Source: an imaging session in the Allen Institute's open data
# An inhibitory see-saw in visual cortex tips one way for one picture and the other way as a mouse quits

Eight photographs were flashed at a running mouse for an hour. Each flash brought a brief response from the inhibitory cells of visual cortex. One picture, whose repeated flashes were among the least effective, had by far the largest lasting effect. As it repeated, activity built up over several seconds in 70% of the inhibitory cells and stayed high even in the gaps between flashes.

That picture pushed on a balance the circuit already had. A large, mostly superficial group of inhibitory cells rose and fell together, and a small, deeper group moved against it. The picture tipped the balance towards the large group, and so did a blank screen. When the mouse gave up its task, 24 minutes in, the balance tipped the other way, although the cells went on signalling each change of picture about as clearly as before.

## The circuit and the experiment

Other work has established several families of inhibitory cell in the cortex. Parvalbumin (PV) cells deliver fast inhibition near the cell bodies of excitatory neurons. Somatostatin (SST) cells inhibit their dendrites. Cells that make vasoactive intestinal peptide (VIP) mainly inhibit SST cells, which inhibit them in return. Further types, including neurogliaform cells, populate layer 1. In models, the mutual inhibition between VIP and SST cells turns small inputs into large shifts in where inhibition lands (Hertäg and Sprekeler, 2019).

In this four-month-old male mouse, the calcium indicator jGCaMP8s was targeted to all inhibitory families, so they could be watched together but not named. A two-photon microscope followed 603 cells in primary visual cortex about 9.5 times a second. They lay in eight stacked planes, 400 µm wide and 42 to 310 µm deep, from layer 1 to around the bottom of layer 2/3. Activity is given here as a percentage change in a cell's fluorescence.

The mouse was at the training stage that introduces natural pictures. One picture flashed for a quarter of a second every three quarters of a second, until another replaced it. A lick just after the change earned water. For 24 minutes the mouse reported 84 of 96 changes, typically in 0.47 s, while licking at 12% of repeats. After that it reported only 14 of 184. It had received about 0.9 mL and was probably sated, since it also ignored 11 of 14 later free drops. It moved for 91% of the session, and its average speed rose from 27 to 39 cm/s when it quit. Losing interest and slowing down, which are easily confounded, therefore came apart.

## A large group and a small one move in opposition

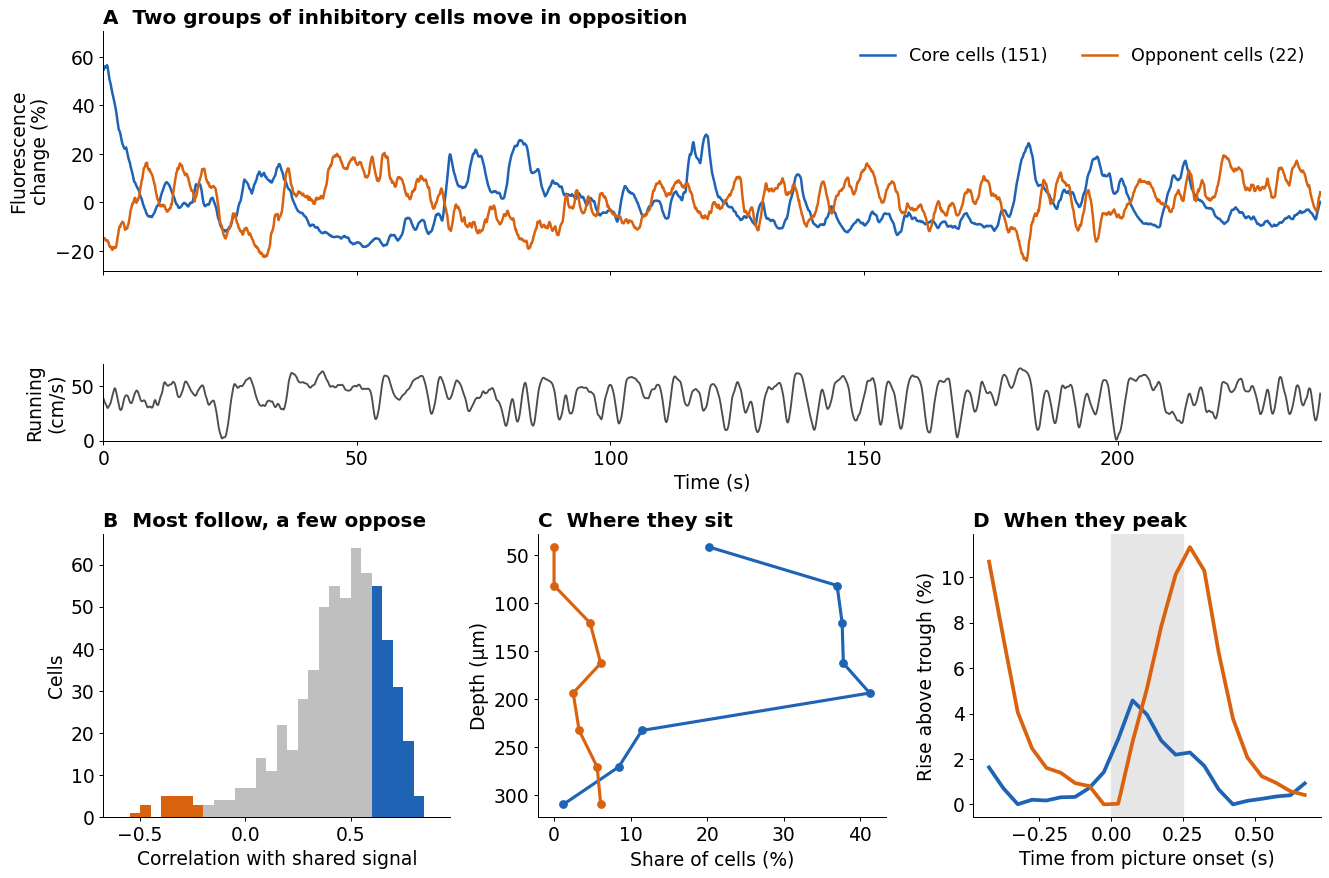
The inhibitory cells shared one dominant fluctuation, with a timescale of about four seconds. It made up 25% of the variation left once pictures, running, licking and reward were accounted for, against under 1% by chance. Of all cells, 84% followed it with a correlation above 0.2.

The 151 closest followers, with correlations above 0.6, are called core cells here. They are the top of a continuum and have no sharp boundary. They made up about 40% of the cells between 82 and 194 µm, but only 1% at 310 µm. The fluctuation spanned the field of view: core pairs correlated at 0.53 within 50 µm and at 0.44 beyond 300 µm. Apart from dips when the mouse stopped, their activity bore little relation to running speed (correlation 0.10).

Twenty-two cells, 4% of the total, went the other way, with correlations below −0.2. These opponent cells were absent from the two shallowest planes and thinly scattered through all the others. The two groups correlated at −0.62, equally in the early, middle and late session. Groups picked from one half of the recording were still opposed in the other half (−0.58).

The opposition needs one qualification. Each cell's light is mixed with the glow of surrounding axons and dendrites, and that glow followed the majority. With the glow left in, only seven opponents were clearly negative and the two groups were uncorrelated. With a little over half the usual amount removed, 20 of the 22 were negative. The effect is probably real, but its size depends on this correction.

The groups also took turns within each flash (panel D, flash shaded). Core cells gave a small response, about 5% from trough to peak, that peaked about 75 ms after the picture appeared. Opponent cells gave a larger one, about 11%, that peaked 200 ms later, as the picture went off. All but one opponent peaked late, but so did about 30% of the other cells.

Some cells started before the picture did. Activity climbed during the blank gap in 131 cells (22%), including 47 core cells but only two opponents. The mouse tended to speed up between flashes, and acceleration enlarged this ramp, but the ramp was still present at steady speed. VIP cells are known to ramp between familiar pictures after long training on this task (Garrett and colleagues, 2020). Here some inhibitory cells already did so at the first natural-picture stage, though the mouse may have seen these pictures on earlier days. The ramp could be anticipation, or simply recovery from the last flash.

One reading is that the core is rich in VIP cells and the opponents are SST cells, which are known for late visual responses and are largely absent from layer 1. Mutual inhibition would then produce the see-saw. This is a guess from depth and timing. A common input with opposite effects on the two groups would look much the same, and the state dependence of inhibitory cells is known to vary even within a family (Bugeon and colleagues, 2022).

## One picture tips the balance over seconds

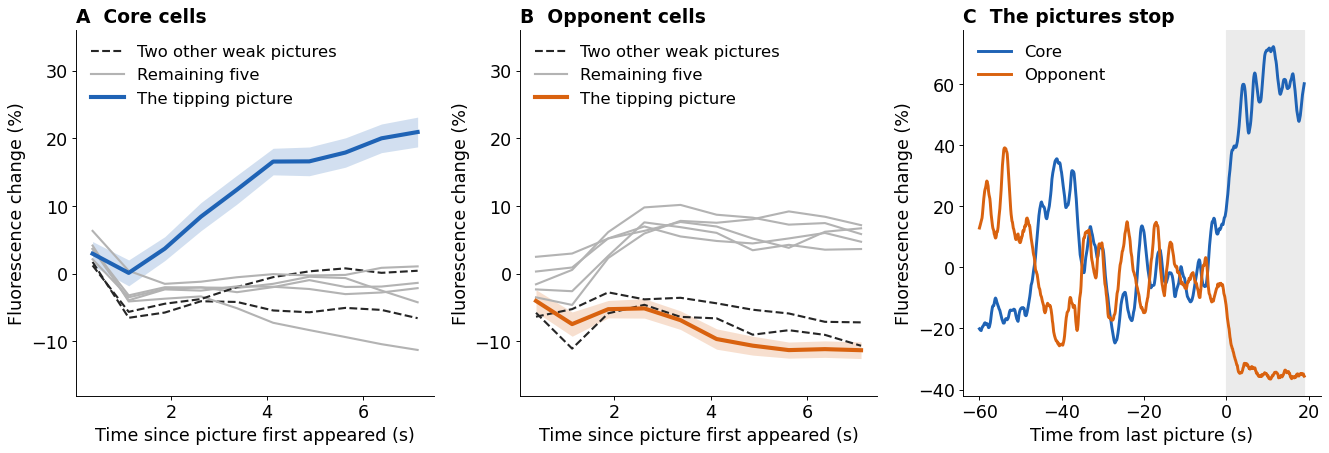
From its fifth flash onwards, one picture held the core cells 22% above their level during the other seven. All 151 shifted in that direction, while the opponents fell by 13% on average. Across the whole population, 421 cells rose reliably and 49 fell. The better a cell followed the shared fluctuation during other pictures, the more this picture raised it (correlation 0.62). Other pictures had smaller lasting effects: two lowered nearly half of all cells, and the core by 5 to 6%.

The tipping picture's effect was slow. It reached half its size after about 2.5 s and levelled off after 6 to 7 s, some nine flashes in. It was just as large in the blank gaps, and it halved within about two seconds of the picture being replaced. The flash responses gave no hint of it. This picture's first flash evoked an ordinary response. Its repeats evoked 2.8%, averaged over all cells, about as little as three other pictures and well below the best (7.7%). What a picture evokes in a quarter of a second thus does not predict where it leaves the core.

The picture came up 39 times, and its effect was 20%, 20% and 27% in the early, middle and late session. It therefore did not need the mouse to be working. Running speed during it differed from the rest by only 0.1 cm/s. With no correction for the surrounding glow, the core's rise was still plain, at 13%, but the opponents fell by only 1%.

A blank screen pushed the same way, and harder (panel C). When the flashes ended, the typical core cell rose by 54% and the typical opponent fell by 34%. Fifteen opponents dimmed even in their uncorrected light, while the tissue around them brightened. This was a single event that happened to follow the tipping picture, and the mouse sped up during it. But the 20 blank seconds before the task showed the same pattern at similar running speeds, with the core 27% higher and the opponents 10% lower than in the first minute of pictures.

VIP cells are known to prefer low contrast and SST cells high contrast (Millman and colleagues, 2020). A plausible guess is that the tipping picture offered little contrast in the part of the visual field that this patch of cortex sees. It would then drive the opponents poorly and let the core escape. The pictures themselves were not available to check this, and a slow change in pupil or gaze is another possibility.

One result argues against simple release from inhibition. Two other pictures lowered the opponents nearly as much (dashed lines), yet the core rose by only about 4% with one and fell with the other. The core probably needs something more, such as excitation of its own or relief from cells that were not recorded.

## The balance tips the other way as the mouse quits

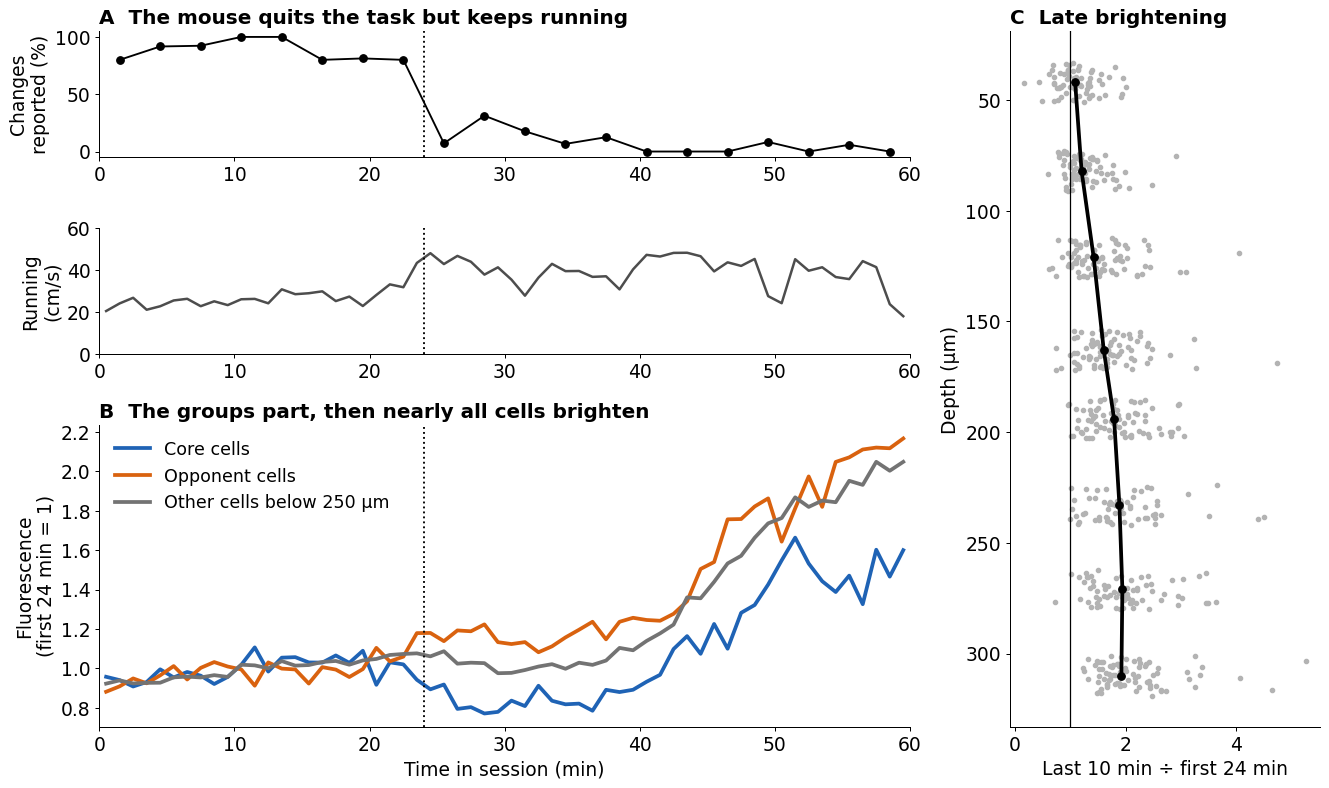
In the 14 minutes after the mouse quit, the typical core cell was 17% dimmer than during the task, and 133 of the 151 fell. The typical opponent was 19% brighter (3% with the glow left in), and 19 of the 22 rose. The fall was not confined to the core: other cells in the upper four planes dimmed by 12%, while the two deepest planes changed little. Drift that depends on depth may contribute, but core and opponents parted even within the same planes. The shift took a few minutes and began around the time the licking stopped. Between the six minutes on either side, with picture and speed allowed for, the core fell by 16% and the opponents rose by 8%.

Running does not explain the fall. Compared with standing still, running is known to raise the activity of VIP, SST and PV cells during visual stimulation (Pakan and colleagues, 2016). Here too the core dimmed during halts, but above about 20 cm/s speed made little difference, and the fall remained at matched speeds. The core may also follow alertness or motivation, with reduced input from acetylcholine or from frontal cortex as a candidate mechanism. If the opponents are SST cells, quitting would bring more inhibition onto the dendrites of excitatory neurons.

High core activity was not required for doing the task, however. The mouse made 12 correct reports in this period, and the core was no more active before them than before misses. The mouse also quit only once, so the link rests on one transition.

## Late in the hour, the deep cells nearly double in brightness

From about minute 40 a different change set in, and it lifted both groups. In the last ten minutes, 90% of cells were brighter than during the task. The typical increase grew smoothly with depth: 9% at 42 µm, 61% at 163 µm and 93% at 310 µm (47% with the glow left in).

Neither running nor focus accounts for it. Average speed was about the same as in the middle of the session, and the focal planes moved by less than 4 µm. A uniform gain in the microscope also fits poorly, since layer 1 barely changed and close neighbours brightened by quite different amounts.

An optical change that depends on depth remains possible. From the middle of the session to the end, the flash response of visually driven deep cells grew by about 70%, nearly in step with their brightness (about 80%). Alternatively, the cells may have been firing more, or their resting calcium may have risen, perhaps after long exertion or prolonged illumination. The cause is unknown, and this rise should not be read as a doubling of inhibition.

## The change signal outlasts the mouse's interest

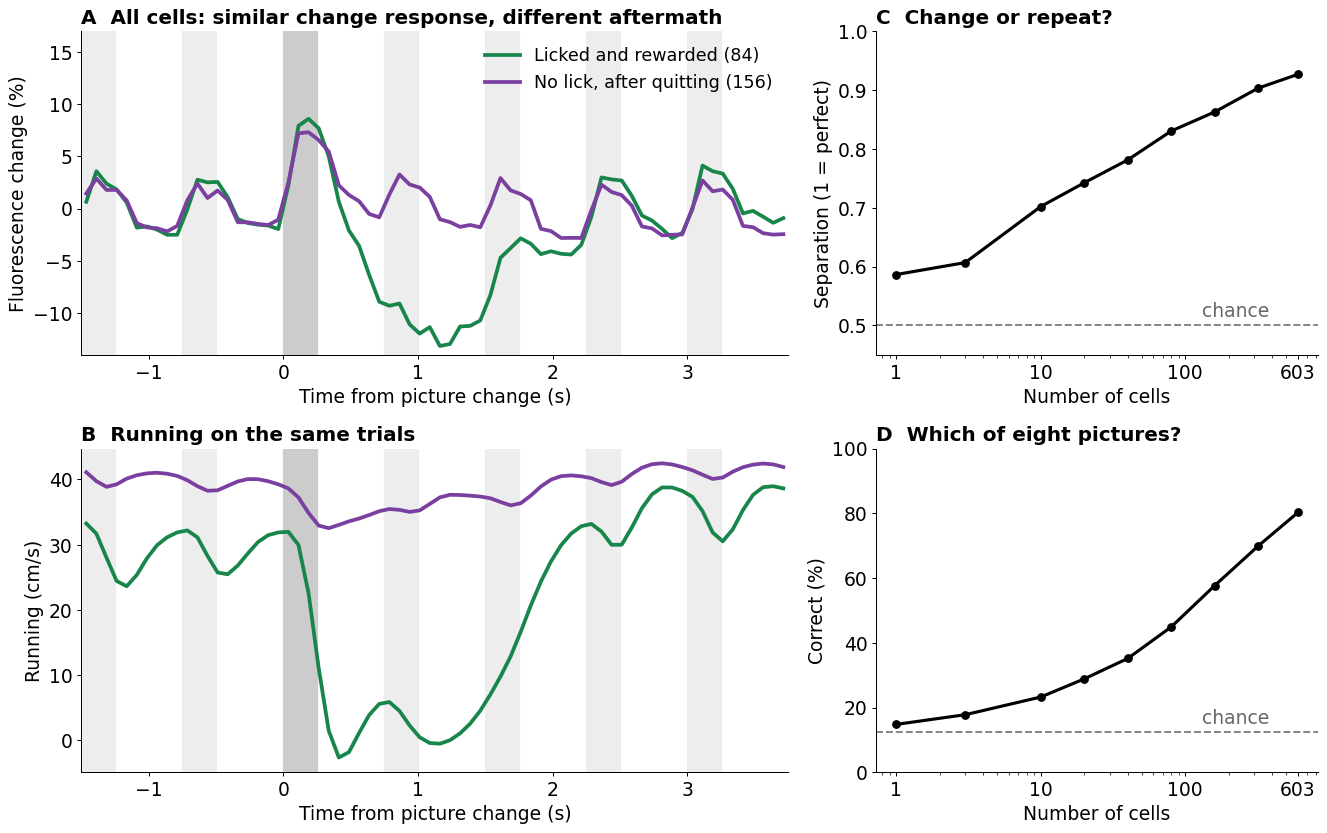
A new picture evoked 1.9 times the response of the same picture repeated, within the first 200 ms. The boost was reliable in 449 cells (74%) and reversed in one. It was about 2.1-fold in the upper four planes and 1.7-fold in the deepest three, and it was gone by the second flash. Adaptation of the excitatory inputs to a repeated picture is the probable cause.

Quitting left this signal intact. The ratio was 1.8 during the task, 2.0 in the middle of the session and 1.9 at the end. On a scale where 0.5 is chance and 1 is perfect, the population separated single changes from repeats at 0.94 during the task. A readout fitted to that period still scored 0.90 on later changes that drew no lick.

The mouse's legs suggest that it still noticed. After changes it did not report, it slowed by 6 cm/s, against 0.5 cm/s after repeats (panel B). The neural signal was not a product of this braking, since it scored 0.87 on changes with no slowing. Nor did it foretell mistaken licks at repeated pictures (0.53). This signal followed what was on the screen, and the decision to lick was probably made elsewhere.

## Stopping to drink quiets nearly every cell

About a second after a correctly reported change, as the mouse stood and drank, 540 cells (90%) fell below their earlier level and only nine rose (panel A). The typical fall was 11%, growing from 4% in layer 1 to 17% at 310 µm. The flash that arrived during drinking evoked almost nothing. Activity recovered a little over two seconds after the change, as running resumed. Unreported changes were followed by no dip.

This was not a swing of the see-saw, because 148 core cells and 13 opponents fell together. It also sits awkwardly with a core rich in VIP cells. In mice learning an auditory task, reward excites most VIP cells across the cortex, including visual cortex (Szadai and colleagues, 2022). Here just one core cell rose, although the halt could have masked a response to reward.

Stopping explains part of the dip. Halts with neither licking nor water lowered activity by about 5%, and the cells' relation to running at other times predicted about 40% of the full dip. Loss of the drive that comes with locomotion is therefore one probable cause. The rest could reflect drinking, or just the greater length of rewarded halts. The surrounding tissue dimmed nearly as much as the cells, so narrowed eyes or brain movement during licking cannot be ruled out.

## Nearly every cell responds, and most prefer some pictures

Hardly any cell was indifferent to the screen. The flash rhythm modulated 596 of the 603 cells, and 523 responded differently to different pictures. Only five did neither. Most of the few cells that missed the rhythm were very dim, so they may have been poorly seen.

Preferences were clear but widely shared. On flashes set aside for testing, a typical cell gave 6% to its best picture and 1% to its worst, and 45% of the selective cells favoured the same picture. Such sharing fits the known tendency of inhibitory cells to pool input from many excitatory neighbours. Yet picture identity explained only about 2% of a typical cell's flash-to-flash variation, and much of the rest was probably measurement noise.

Naming the picture from one flash therefore took many cells (panel D). Where chance was 12.5%, ten cells were right 23% of the time, 80 cells 45% and all 603 cells 80%. Sixty cells from one of the top three planes reached about 32%, and sixty from one of the bottom four reached 40 to 45%. The 22 opponents reached 43%, against 24% for the same number of core cells.

Detecting a change took fewer cells: ten scored 0.70, 80 scored 0.83 and all scored 0.93 (panel C). Running was also widely represented, with 20 cells accounting for 25% of the short-term variation in speed and the whole population for 64%.

In this one mouse, then, inhibitory cells worked on two timescales. Fast responses, more informative about the picture at depth, marked each flash and each change whether or not the animal was working. Around them a slow balance, strongest in upper layer 2/3, shifted with the scene and, once, as the animal lost interest. Molecular identification of the 22 opponent cells would be the most direct test of whether that balance is the contest between VIP and SST cells.

